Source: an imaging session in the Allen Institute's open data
# A visual cortex that pauses after each flash, and rings when the mouse falls quiet

Twenty-four minutes into a training session, a mouse stopped responding to the stripes on its screen. Within seconds its primary visual cortex changed too. Thousands of neurons began to rise and fall together about three times a second, and their largest joint burst now came between the pictures, on a blank screen. Some twenty minutes later the rhythm lifted and the visual responses grew to their strongest of the session. The mouse went on ignoring most of what it saw.

The session therefore separates three things that are easily confused: the state of the cortex, the information it holds, and the animal's willingness to act. It also shows that the top third of a millimetre of cortex is far from uniform. Its deeper cells report the stimulus steadily, while its superficial cells respond sparsely and emphasise change.

## The circuit and the experiment

Signals from the eye pass through the thalamus and enter primary visual cortex mainly in layer 4 and lower layer 3. From there they spread upwards through layers 2 and 3, under the control of local inhibitory cells and of inputs that signal arousal and movement.

This adult female mouse made a fast calcium indicator, jGCaMP8s, concentrated in the cell bodies of excitatory and inhibitory neurons alike. The two types cannot be told apart here. A two-photon microscope followed 3,357 neurons at eight depths in one column 400 µm wide, sampling each about 11 times a second. I call 56–124 µm superficial (1,009 cells), 166–203 µm middle (1,049) and 240–321 µm deep (1,299). The deep group probably spans lower layer 3 and the top of layer 4. Activity is given as percentage change in fluorescence from a cell's slowly moving baseline, and differences in percentage points. This scale runs somewhat larger in deep cells.

The mouse was at an early stage of learning to detect changes. One of four striped gratings appeared for 250 ms, followed by 500 ms of blank screen, over and over. On 268 of the 4,808 flashes the stripes turned by 90 degrees, and the task was to lick within 750 ms for water. Licking too early postponed the change, so changes came more often once the mouse stopped. The fastest cells responded about 40 ms after each onset, so the stimulus and imaging clocks agree.

Licks are the only behaviour available. Without running speed or pupil size, every statement about arousal below is an inference.

## One hour, three states

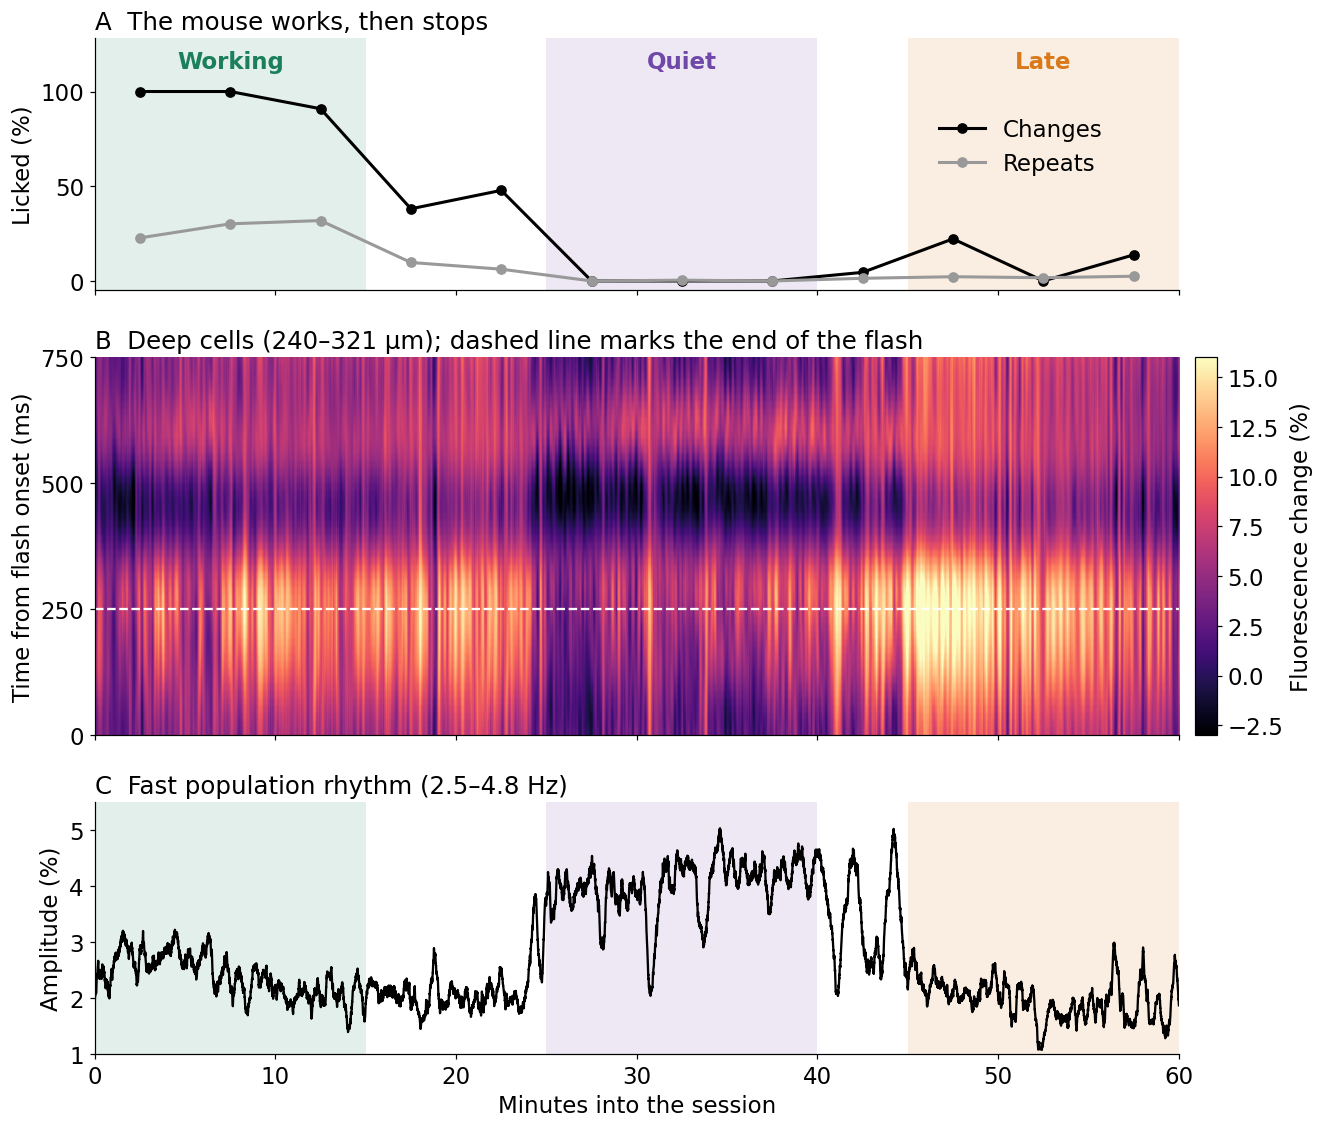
**1. The cortex recovered, but the behaviour did not.** Three 15-minute periods, picked by eye, capture the hour. In the *working* period, minutes 0–15, the mouse caught 28 of 29 changes with a median reaction time of 320 ms. It also licked at 28% of comparable unchanged flashes. In the *quiet* period, minutes 25–40, it caught none of 91 changes. In the *late* period, minutes 45–60, it caught 10 of 81.

Responsive neurons answered their preferred grating with a rise of 15 points while the mouse worked, 12 points in the quiet period and 19 points on late flashes free of licking. The pattern of responses across cells also came back. The late pattern correlated at 0.86 with the working pattern, whereas the quiet pattern, though nearer in time to both, correlated with them at only 0.73 and 0.75. Bleaching or steady drift would not produce this return, and the focus ended within 3 µm of where it began. An hour of repetition left no net loss of response, although the changes of state could hide a slow one.

The population never lost the stimulus. A linear readout trained in the working period named the orientation on 99.8% of quiet flashes and on every late flash. It was right on 89 of the 91 changes that the quiet mouse ignored.

Nor did the rhythm start the decline. Between minutes 15 and 24 the mouse caught only 19 of 41 changes, yet the rhythm was weaker than in the first seven minutes, when it caught all 13. My reading is that motivation faded first, perhaps as thirst eased, and arousal dropped afterwards. The late period may reflect a restless or running animal with little interest in water. Whatever the cause, strong responses in this cortex did not mean that the mouse was doing the task.

## The pause and the rhythm

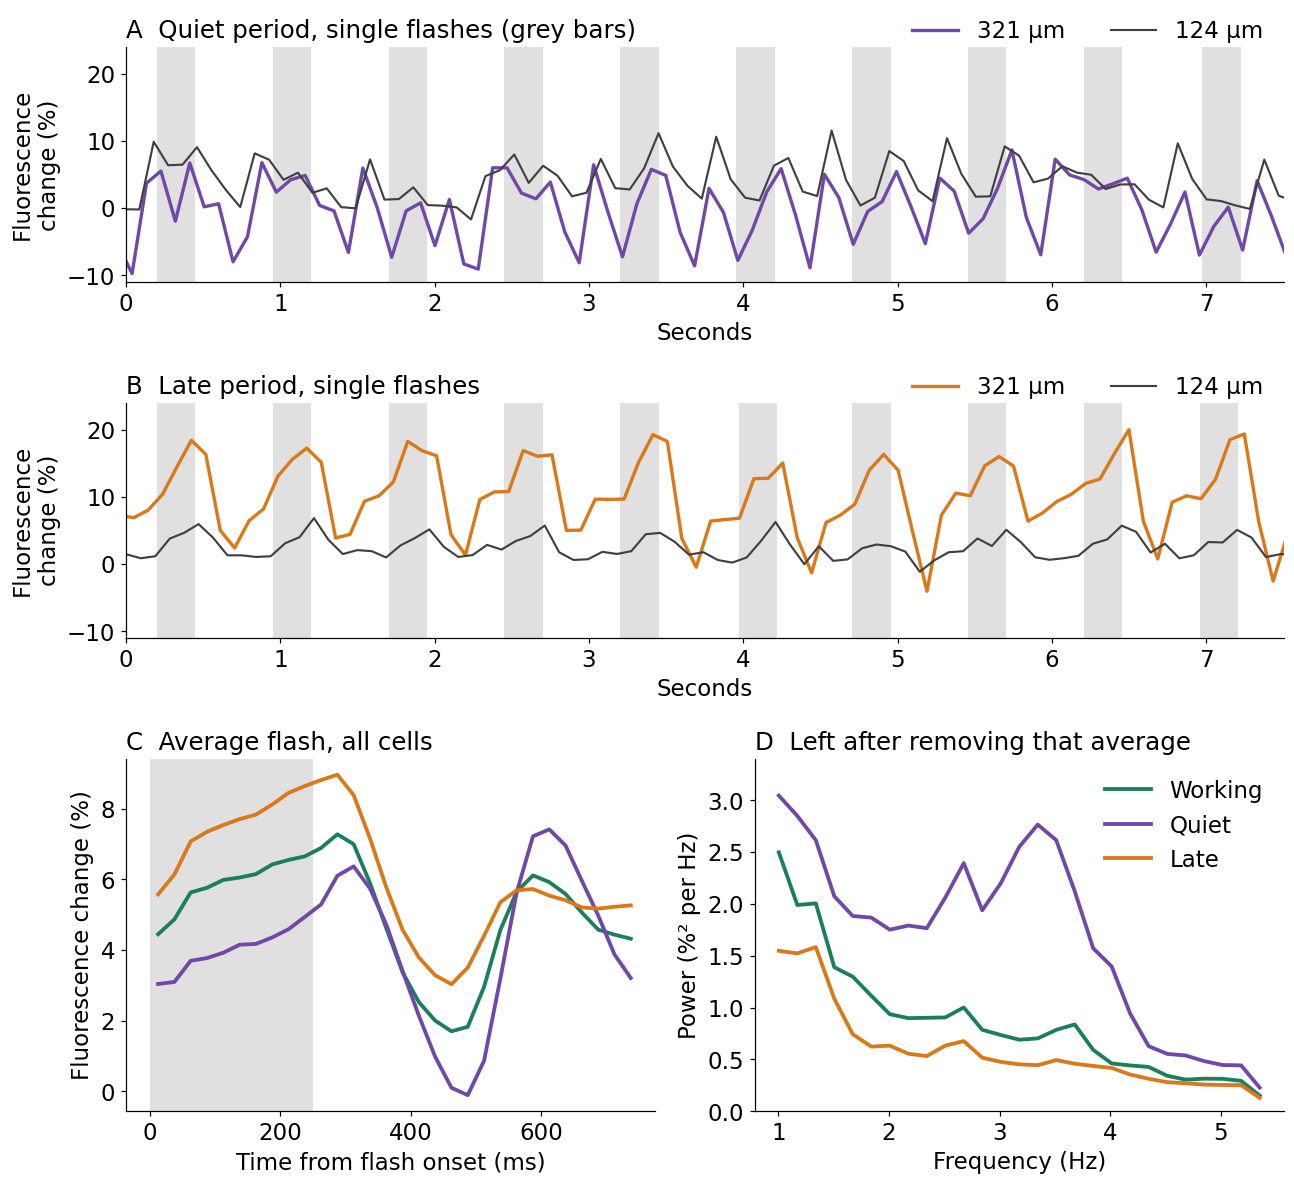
**2. When the grating vanishes, most of the column pauses.** Panels A and B show the average of all cells at two depths, flash by flash, in two selected stretches. In every state, activity fell steeply after the flash and reached a trough about 215 ms after the screen went blank (panel C). During work, the population average dropped from 7.3% to 1.7%, well below the 4.4% at which the flash had begun.

This is more than the fading of visual responses. The fall was reliable in 88% of all cells, and in 83% of the cells that no grating drove, where it was typically 2 points. Some of that is light shared with neighbouring tissue, but subtracting the whole of each cell's surrounding signal, a harsh correction, still leaves 67% and 50%.

An accident of the display shows what sets the timing. A few hundred flashes ran one screen frame short or long. After flashes of 233, 250 and 267 ms, the trough came 450, 465 and 482 ms after onset. The pause thus tracks the end of the stimulus almost millisecond for millisecond.

Calcium signals lag behind spikes, so firing must drop earlier than the trough suggests. A likely mechanism is that the disappearance sends a brief volley through thalamus and cortex, recruiting inhibition that outlasts the excitation. The data cannot distinguish inhibition within the cortex from a withdrawal of thalamic drive.

**3. In the quiet state, the pause becomes a rhythm near 3.3 Hz.** Neurons came out of the pause with a joint rebound. Averaged over a tenth of a second, it measured 3.8 points during work and 2.2 points late, but 6.4 points in the quiet period. There it peaked about 360 ms after the grating had gone and overtopped the average response to the grating itself. A second trough often followed the first by about 0.3 s, just as the next flash arrived.

The flashes paced this rhythm, but it was not a fixed copy of them. With the average flash response removed, a broad peak remained at 3.3 Hz (panel D). That is five cycles for every two flashes, so the circuit's own frequency may differ somewhat. Power around the peak was 3 times the working level and 4.5 times the late level. The circuit could also ring unprompted: one bout of four troughs occurred on the blank screen before the task began.

Nearly the whole column took part. Of all cells, 99% followed the rhythm seen at other depths, or 82% after the harsh correction. Only 0.2% ran against it. Movement of the brain should brighten some cells and dim others, so this one-sidedness favours a neural origin. Relative to the cells' raw brightness, the swing was about one and a half times as large at 321 µm as at 124 µm. All depths moved within about 25 ms of one another.

Electrical recordings in awake mice have found a visually evoked 3–5 Hz oscillation that reduces the responsiveness of cortical cells (Einstein and colleagues, 2017) and have tied this rhythm to the loop between thalamus and cortex (Nestvogel and McCormick, 2022). Familiar stimuli promote a similar one (Gao and colleagues, 2021). This is probably the same phenomenon, seen in thousands of cell bodies at once. My guess is that at low arousal each pause lets thalamic cells hyperpolarise enough to fire a rebound burst, which starts the next cycle.

## Depth changes what a neuron reports

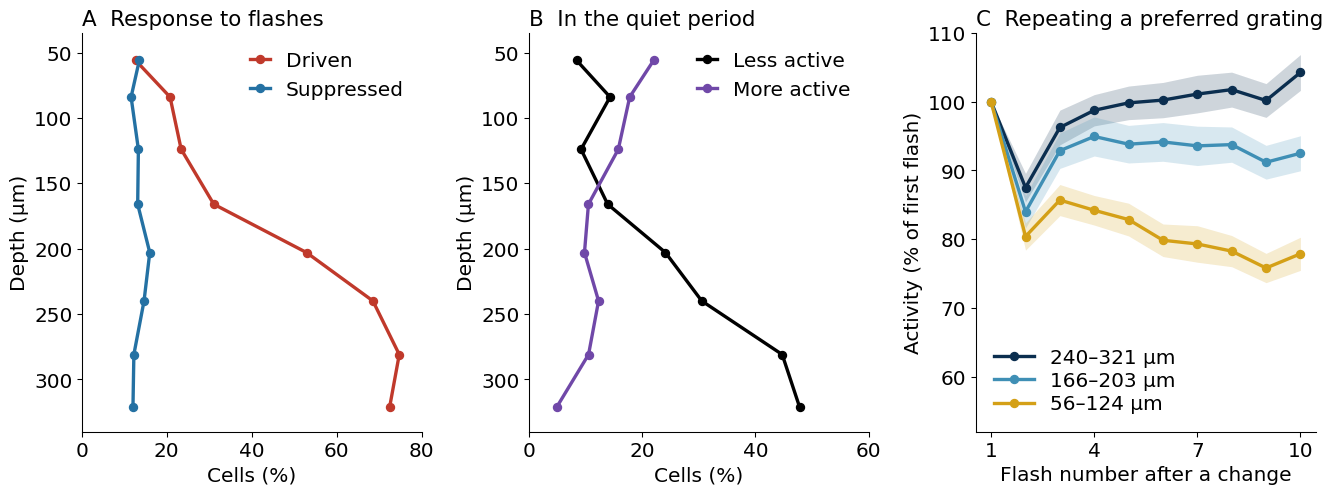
**4. Deep cells carry most of the response and most of the change in overall activity.** At least one grating drove 47% of the cells, meaning a reliable rise of over 3 points in each of two independent halves of the trials. No cell passed this test with scrambled flash times. The fraction climbed from 21% of superficial cells through 42% of middle cells to 72% of deep cells (panel A). The harsh correction left the gradient intact, at 20%, 35% and 63%. Counting reliable rises of any size makes it shallower, at 45%, 64% and 82%. That resembles the near doubling from layer 2 to layer 4 that O'Herron and colleagues (2020) found in anaesthetised mice.

Deep cells also followed the state. Their mean activity went from 6.1% during work to 4.2% in the quiet period and 8.5% late. Superficial cells held at 4.5%, 4.6% and 4.3%. Among deep cells, 40% were at least 2 points less active in the quiet period than in both other periods, against 11% of superficial cells (panel B).

Such slow comparisons depend on the baseline, which in deep cells brightened by about 8% over the hour. Against a fixed baseline, the deep average was slightly higher in the quiet period than during work. Faster changes are firmer evidence. Even with that fixed baseline, deep cells dropped by nearly 4 points when the rhythm set in at minute 24, while superficial cells rose by 1. For the next twenty minutes, deep activity sank whenever the rhythm strengthened (correlation −0.8).

The steady superficial average hides a real change. Responsive superficial cells lost a third of their flash response in the quiet period, while the rebound between flashes grew. State thus altered how much the deep cells fired, and mainly when the superficial cells fired. A plausible reason is that deep cells sit closer to the thalamic input and inherit its sustained, arousal-dependent drive.

**5. Superficial cells adapt and stay adapted; deep cells recover.** When a preferred grating appeared and then repeated, cells at all depths were less active on the second flash (panel C). They then diverged. By the seventh to tenth flashes, superficial cells were at 78% of their first-flash activity (95% interval 74–82%). Deep cells, having dipped to 88%, were back at 102% (98–107%). Their dip was only half as large on missed changes outside the quiet period.

Some of that recovery is activity carried over from the previous flash. Counting only the fresh rise on each flash, superficial cells kept 48% and deep cells 80%. The size of adaptation depends on the measure, but its ordering by depth does not.

Individual neurons had consistent habits, correlating at 0.86 between halves of the trials. Among driven superficial cells, 28% weakened with repetition and 10% strengthened. Among driven deep cells the balance reversed: 12% weakened and 22% strengthened.

A change stood out most consistently near the surface. It lifted mean superficial activity from 4.7% on the preceding flash to 6.8%, but deep activity only from 8.8% to 9.5%. The superficial excess did not require a response from the mouse. It was 2.8 points during work, 1.3 in the quiet period and 2.2 on missed late changes. The deep average mixes states: activity fell by 0.9 points at quiet changes but rose by 1.7 at missed late ones, on a much higher background.

Fresh cells replacing adapted ones would produce the excess, with no need for a prediction. Other work attributes weakening in layer 2/3 to parvalbumin interneurons and strengthening to a subset of somatostatin interneurons (Heintz and colleagues, 2022). That balance may shift with depth, but it was not tested here.

## Cells that respond when a pattern leaves

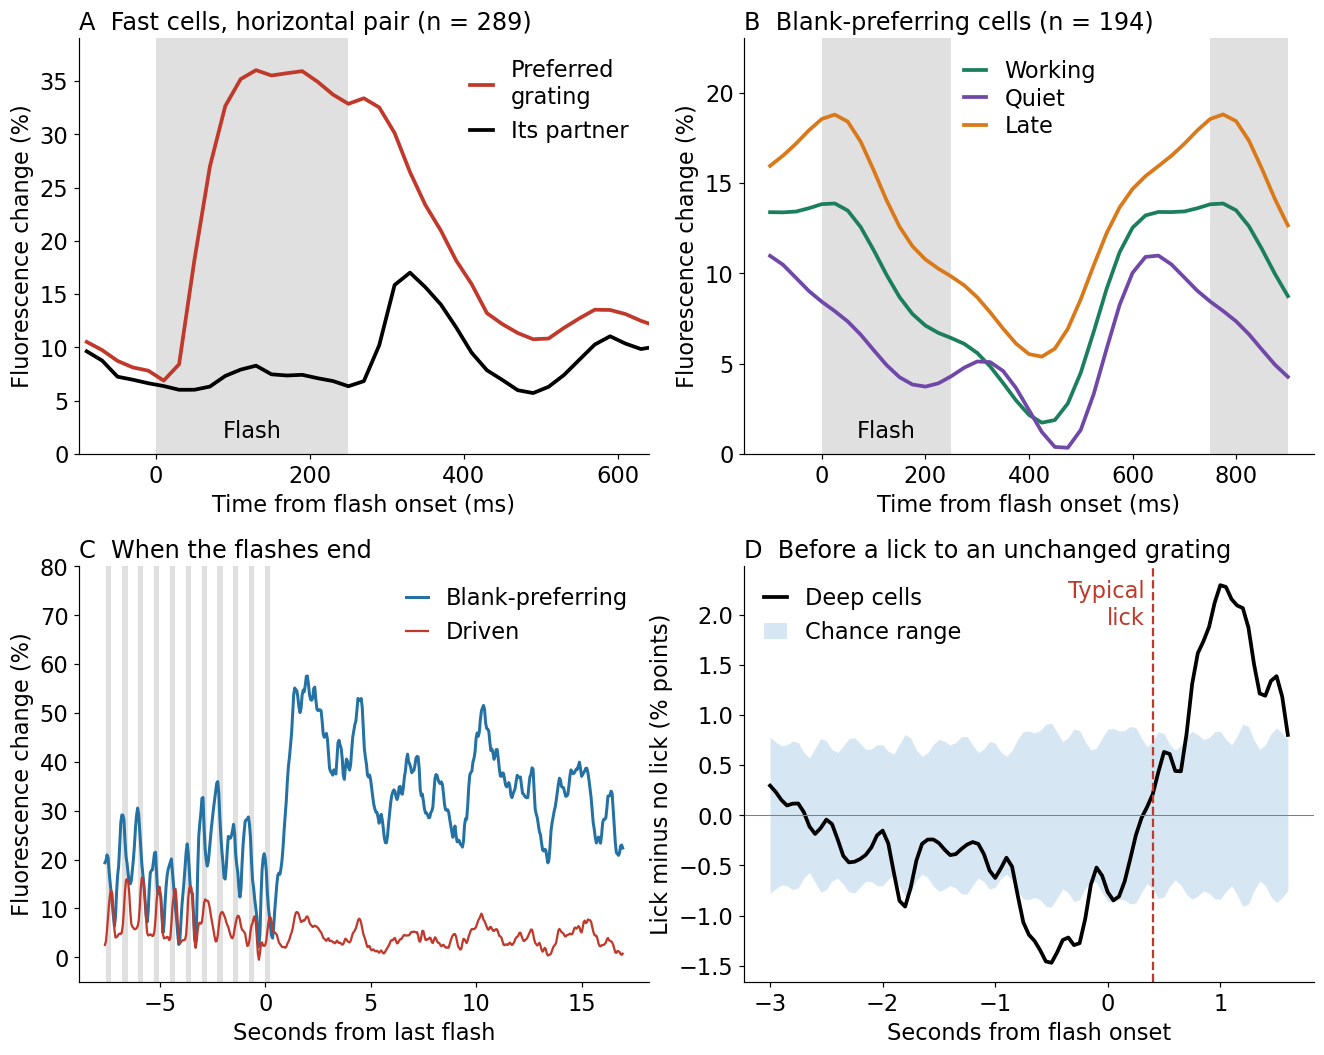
**6. Fast cells treat the end of one grating as the start of its opposite.** The four gratings form a horizontal pair and a vertical pair, going by the usual naming convention. The task never asked the mouse to tell the members of a pair apart, but the neurons did so.

Of 289 cells that responded quickly and strongly to one horizontal grating, 84% gave less than a third of that response to its partner on independent trials. On average they rose by 24 points for one and not at all for the other. Yet 56% responded when the partner *disappeared*, again after about 40 ms, lifting the group by about 8 points (panel A). This is the classic behaviour of simple cells, and it suggests that the partners have their light and dark bars roughly exchanged. Removing a dark bar brightens a patch of retina, just as presenting a light bar does. The end of a flash is therefore a stimulus in its own right, and these cells could contribute to the volley that precedes the pause.

The vertical pair was less cleanly separated. Only 49% of its fast cells were as selective, and 25% responded to the partner's disappearance. A population readout never confused the horizontal partners in 2,400 flashes, but it confused the vertical partners on 11%. These errors came in runs: after one, the next flash was misread 71% of the time. Head-fixed mice move their eyes mainly sideways, which would slide vertical bars across receptive fields and leave horizontal bars in place. That is a guess without an eye trace, but it would mean that the eyes rewrite the code for one orientation while sparing the other.

**7. A minority of cells prefer the blank screen.** Gratings suppressed 452 cells (13%) that no grating drove. Unlike the driven fraction, this share hardly varied with depth, staying between 12% and 16%.

Of these, 194 had been clearly more active on the blank screen before the task than during the first flashes. During the task each grating pushed them down, and they climbed back through the gap. In the late period they were still climbing when the next flash arrived; in the quiet period they joined the rebound and then sank (panel B). When the flashes ended, 78% of them increased their activity. Their mean was 9% over the last two minutes of the task and had already reached 17% in its final seconds, perhaps through arousal. It then rose to 35% for the remaining 20 seconds or so (panel C), well above any equally long stretch of the task. The other 258 cells were pushed down by each grating in much the same way, but only half of them became more active on the final blank screen.

Inhibitory VIP cells are known to ramp up between familiar images in this task (Garrett and colleagues, 2020), and some of the blank-preferring cells may be of that type. Their climb resembles anticipation of the next flash. Because their activity persisted long after any flash was due, release from suppression is the simpler explanation.

## Just before a lick

**8. The cortex dips slightly before a mistaken lick.** One might expect a false alarm to follow a chance surge of activity that mimics a change. Instead, the lead-up was a lull. In the first 24 minutes the mouse licked at 149 of 735 unchanged flashes that came after at least two seconds without licking. In the 750 ms before those flashes, deep cells were 1.0 point less active than their usual 6.2%, comparing moments matched for time in the session and time since the last lick (p ≈ 0.001). The dip was deepest about 0.9 s before the lick and gave way to a rise afterwards (panel D). It appeared in all three depth groups and survived the harsh correction.

It is a weak predictor. Activity was lower before a lick than before a non-lick in only 58% of comparisons, where chance is 50%. It did not distinguish 19 hits from 22 misses while performance was declining, though so few trials could hide a dip this small. After minute 24 the sign reversed, and 40 stray bouts of licking were preceded by a rise of 1.6 points.

The cortex is probably reflecting what the body is doing. A working mouse may slow down or hold still before it licks, whereas a resting mouse must first rouse itself. Nothing here shows that these neurons cause the decision.

## What the session adds up to

In this one column of one mouse, the identity of the stripes stayed available all hour. What varied was the activity around it: how hard the deep cells fired, and whether the pause after each flash ended gently or set the circuit ringing. Depth shaped the message, with a steady report below and an emphasis on change above. The late misses, when responses to both gratings and changes were strong, most likely arose beyond this circuit. Whether the rhythm grows as the gratings become familiar, or fades as the mouse learns to stay on task, needs other days of training to answer.

